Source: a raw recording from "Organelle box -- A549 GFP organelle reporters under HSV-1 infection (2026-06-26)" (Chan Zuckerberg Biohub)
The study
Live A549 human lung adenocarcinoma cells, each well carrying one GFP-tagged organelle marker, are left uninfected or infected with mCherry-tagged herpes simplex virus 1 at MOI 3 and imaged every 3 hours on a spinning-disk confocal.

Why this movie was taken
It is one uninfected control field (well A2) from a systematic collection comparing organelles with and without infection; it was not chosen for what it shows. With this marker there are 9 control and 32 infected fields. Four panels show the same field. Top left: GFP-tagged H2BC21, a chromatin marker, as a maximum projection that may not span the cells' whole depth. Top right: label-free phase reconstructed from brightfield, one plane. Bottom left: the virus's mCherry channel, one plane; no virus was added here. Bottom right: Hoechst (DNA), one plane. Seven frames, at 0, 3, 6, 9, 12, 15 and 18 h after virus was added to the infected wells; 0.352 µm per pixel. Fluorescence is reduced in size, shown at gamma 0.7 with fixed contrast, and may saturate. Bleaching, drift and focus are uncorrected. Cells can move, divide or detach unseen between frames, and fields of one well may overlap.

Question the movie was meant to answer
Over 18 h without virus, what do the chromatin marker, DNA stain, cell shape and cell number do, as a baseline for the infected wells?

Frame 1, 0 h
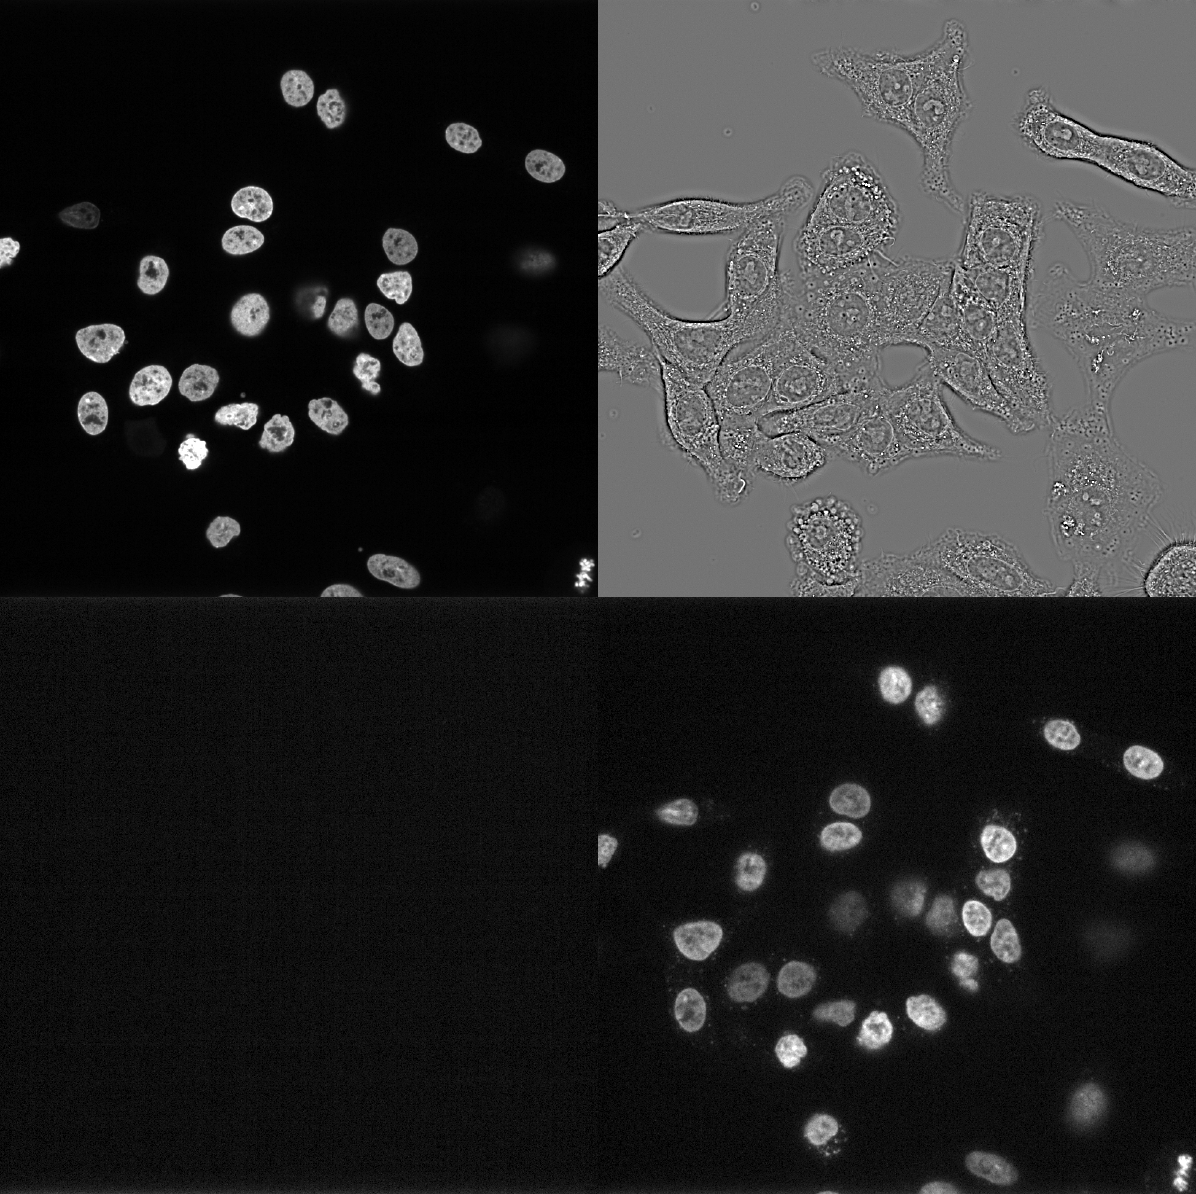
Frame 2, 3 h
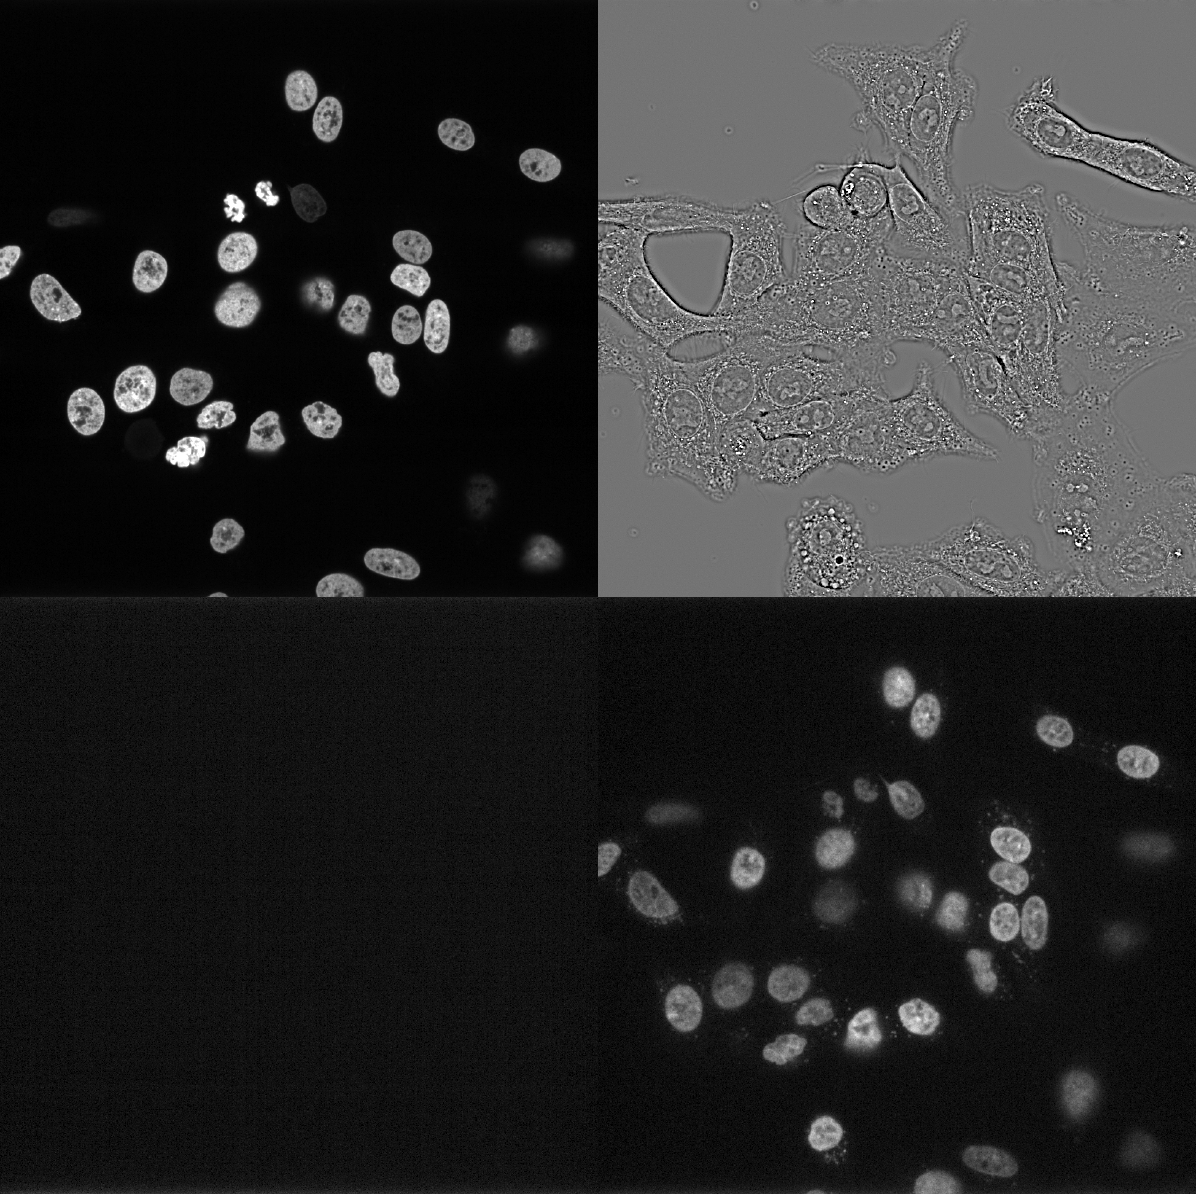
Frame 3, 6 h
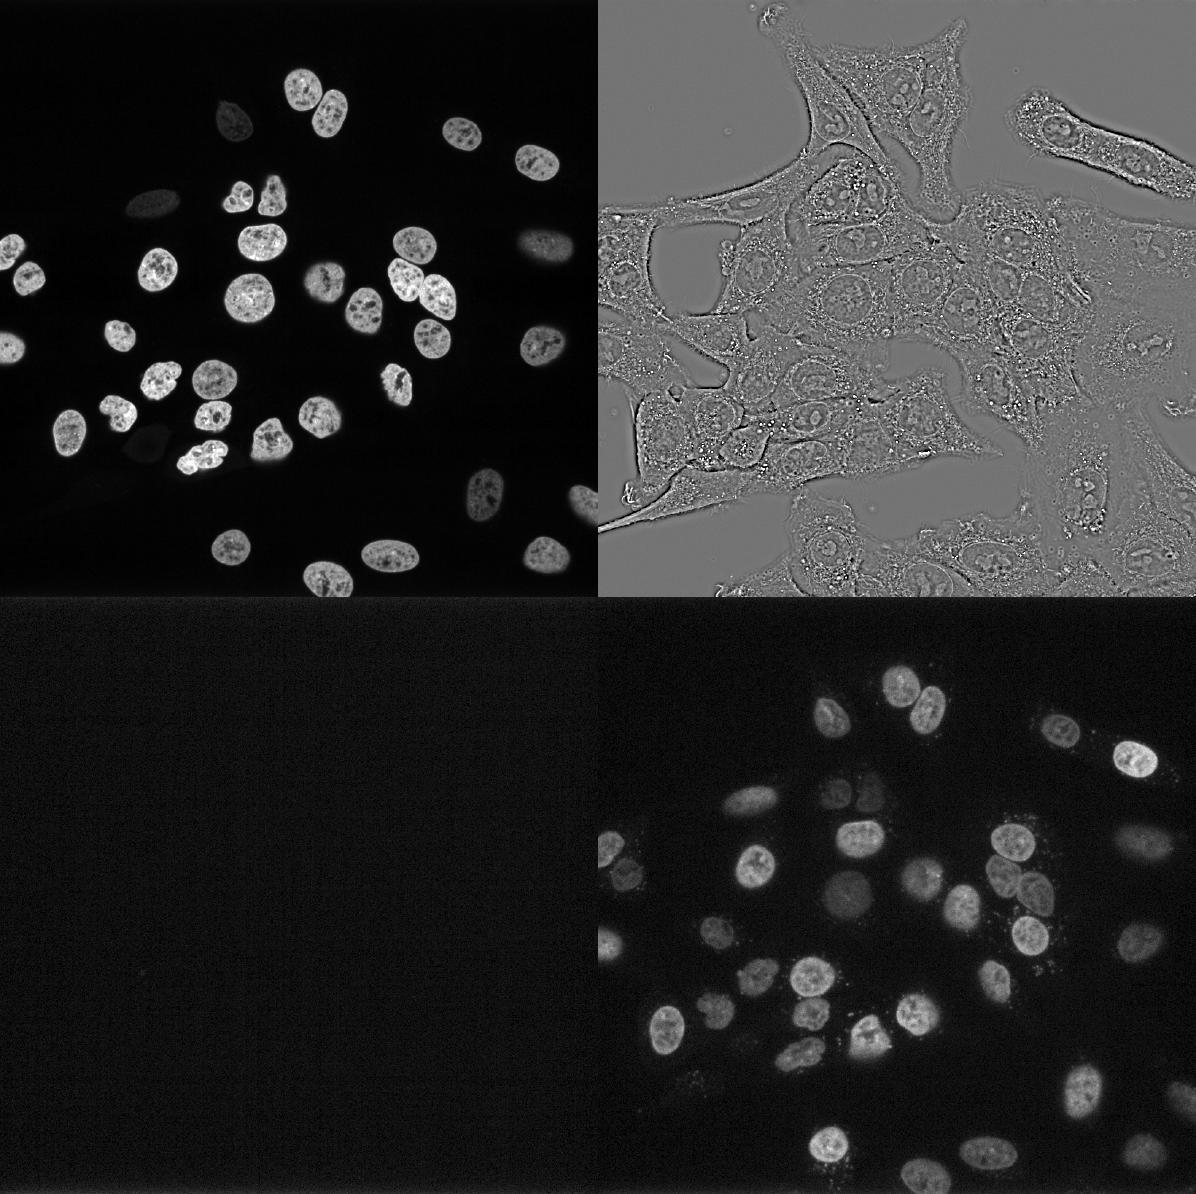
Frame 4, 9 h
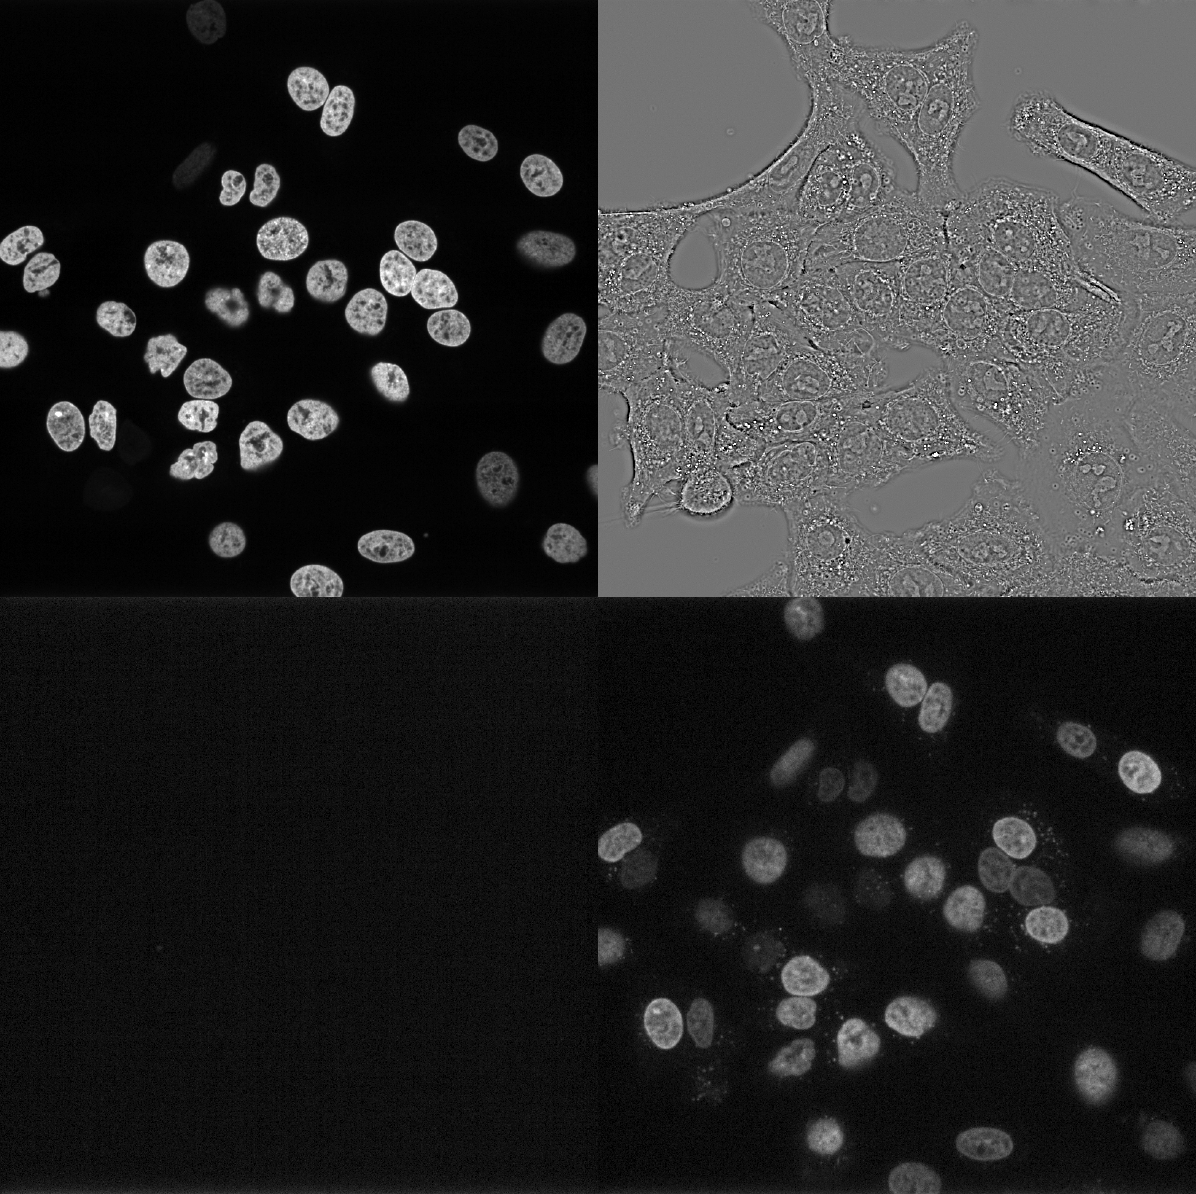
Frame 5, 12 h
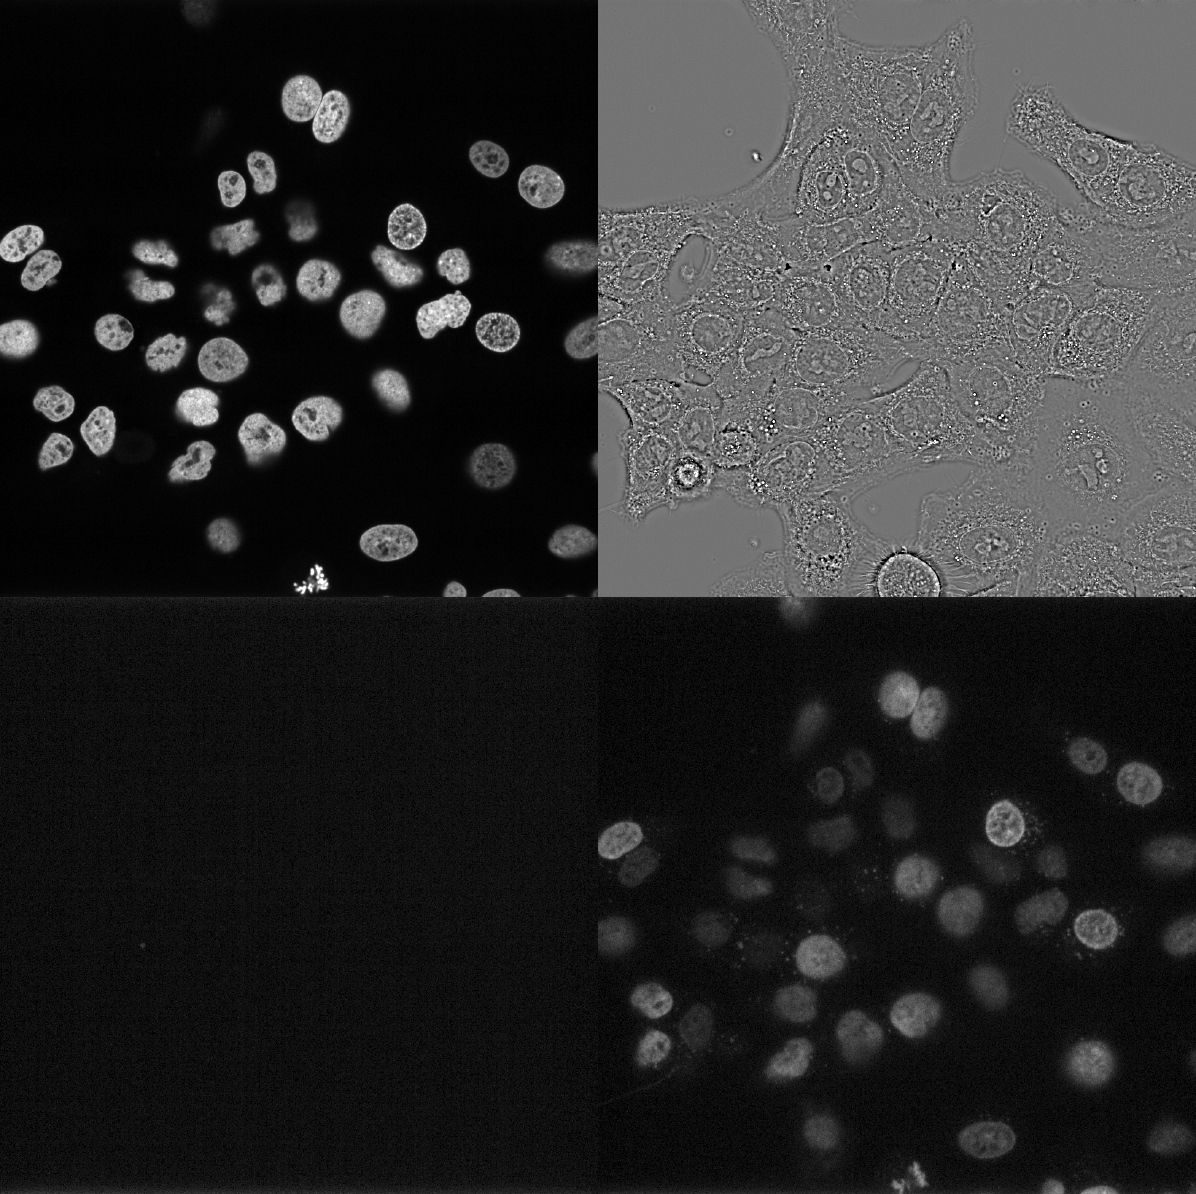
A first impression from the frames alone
A compact, bright, cleft nucleus sits beside a cell with no labelled nucleus, possibly the unequal products of one failed division. Seen: at 0 h a small, very bright, lumpy nucleus lies next to a cell with a faint diffuse GFP glow and no nucleus in H2B or Hoechst. The lumpy nucleus enlarges (about 88, 111, then 137 µm² by 6 h), dims and stays single and cleft. A faint glow without a nucleus remains visible near it in later frames. Established: chromatin decondenses and nuclei grow after mitotic exit, and a cell without DNA can survive and crawl for hours. Inference: cytokinesis may have left all the chromosomes in one daughter, giving a restitution-like nucleus and an anucleate cytoplast. The division itself precedes the movie, so the sister relationship is a guess. The glow could also come from an unlabelled, Hoechst-excluding cell.

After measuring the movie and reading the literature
Nucleus-free cell body persists beside a lobed nucleus
In one field of uninfected lung cancer cells, a small cell body with no detectable nucleus keeps its place for 18 hours next to a cell with one many-lobed nucleus; whether the two came from the same faulty division was not filmed and remains a guess.

The division that would link these two objects is not in the movie, and DNA content cannot be measured from it, so the proposed unequal division is untested. What is seen is one nucleus-free cell body, in 7 of 7 frames, in 1 of 6 movies.

At 0 h a body about 15 µm across sits at the lower edge of the island. It has an even, faint GFP glow, about seven times the median of neighbouring cytoplasm but only about three times the signal around the lumpy nucleus. It has no H2B nucleus, no Hoechst nucleus, and no envelope or nucleoli in phase. Phase shows closed edges at 6, 15 and 18 h, less clearly at 9 h. The glow roughly halves over 18 h. Soluble H2B-GFP that no nucleus imports would explain it, but the body is brighter than mitotic cytoplasm away from chromosomes and autofluorescence was not tested.

About 17 µm away is a small, bright, lumpy nucleus. It expands from 110 to 177 µm² by 9 h, dims by half, and stays single and deeply lobed to 18 h, as expected after an abnormal mitotic exit. It is larger than the one normal daughter pair I followed. Against a doubled genome, its H2B falls to about 1.1-1.25 times the field median from 9 h, its area then equals the median, and apparent metaphase plates score no higher than daughters in the same measure.

Proximity and the lack of an equally condensed partner among 28 nuclei at 0 h favour a sister link. Against it, no bridge is seen, the body is already flat while the nucleus is condensed, and the two differ in cytoplasmic signal. A second nucleus-free body forms and vanishes in the same corner between 6 and 15 h, so such pieces can arise otherwise. I give sisters about 25% and unrelated neighbours about 45%.

Could the data handling have made it? Maximum projection adds glow from thick regions and may miss depth, and Hoechst and phase are single planes, so a nucleus outside all imaged planes is not strictly excluded; seven frames and three channels make it unlikely. Clipping and projection could have produced the apparent H2B excess. Three-hour sampling hides the origin.

Other movies gave no repeat: 0 of 5, with 10 of 13 detector hits inspected. The record has no paper. The nearest opened work is induced one-sided cytokinesis, slippage nuclei and artificial cytoplasts. What is left is one spontaneous example of unknown origin.

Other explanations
R1. Unrelated neighbours: a cytoplast shed earlier by another cell next to an unrelated abnormal-exit nucleus, about 45%. For: the second nucleus-free body at 6-12 h shows such pieces can appear here with no division seen. Against: that one disappears, the main one persists. 
R2. The body is a thick lobe of a nucleated cell, about 12%. For: the second body behaves like one, and edges are unclear at 9 h. Against: closed phase edges at 6, 15 and 18 h. 
R3. Unlabelled, Hoechst-excluding cell, about 3%. Against: phase shows no nuclear outline. 
R4. Out-of-focus nucleus, under 3%. Against: sharp edges, unlike true defocused nuclei such as x509,y342. 
R5. The lumpy nucleus is an ordinary or high-expressing daughter, possibly sister of the nucleus at (238,415), about 15%. For: that neighbour is small at 0 h and grows 127 to 233 µm². Against: it is less condensed at 0 h (2% versus 45% saturated). 
R6. Dying nucleus, under 5%. Against: it expands and persists to 18 h.

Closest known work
Nearest opened: PMC3672163 (in part), drug-induced monopolar cytokinesis in HeLa. Same: a furrow forming away from a one-sided chromosome mass. Differs: drug-induced; passages read do not describe a DNA-free product's fate. 
PMC11830093 (opened in part): SRBD1 loss; separating DNA collapses together and decondenses. Same: one nucleus from an attempted division. Differs: induced, no cytoplast in passages read. 
PMC13672370 (opened in part): mitotic slippage gives tetraploid cells with deformed nuclei; cytokinesis failure does not. Same: irregular single nucleus. Differs: induced, mainly RPE-1, no anucleate partner in passages read. 
PMC7500557 (opened in part): artificially enucleated REF52 and HT1080 cells; cites work that cytoplasts polarise and migrate. Same: body without nucleus keeps its form. Differs: made by enucleation. 
PMC12341899 (opened in part): enucleated amoebae migrate. Differs: organism, origin. 
PMC6721694 and PMC7502055 not opened. 
Left as new: only a single spontaneous, untreated A549 example of a persistent nucleus-free body, with its origin unseen.

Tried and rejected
1. Defocus or neighbour spill-over as the source of the body's glow: rejected by sharp GFP edges matching phase edges. 
2. Ploidy from projected H2B and Hoechst: failed. Apparent metaphase plates score no higher than daughters, and Hoechst relative to the median runs from about 1.0 at 3-9 h to over 3 at 15 h for the same nucleus. 
3. Glow around the lumpy nucleus as a kinship marker: 0.006 at 0-3 h, 0.011 at 6 h, 0.004 at 18 h in the nearest shell; does not match the body and includes spill-over. 
4. A second condensed daughter near the lumpy nucleus: none at 0 or 3 h. 
5. Repeats in five movies: none, with 3 of 13 hits not inspected.

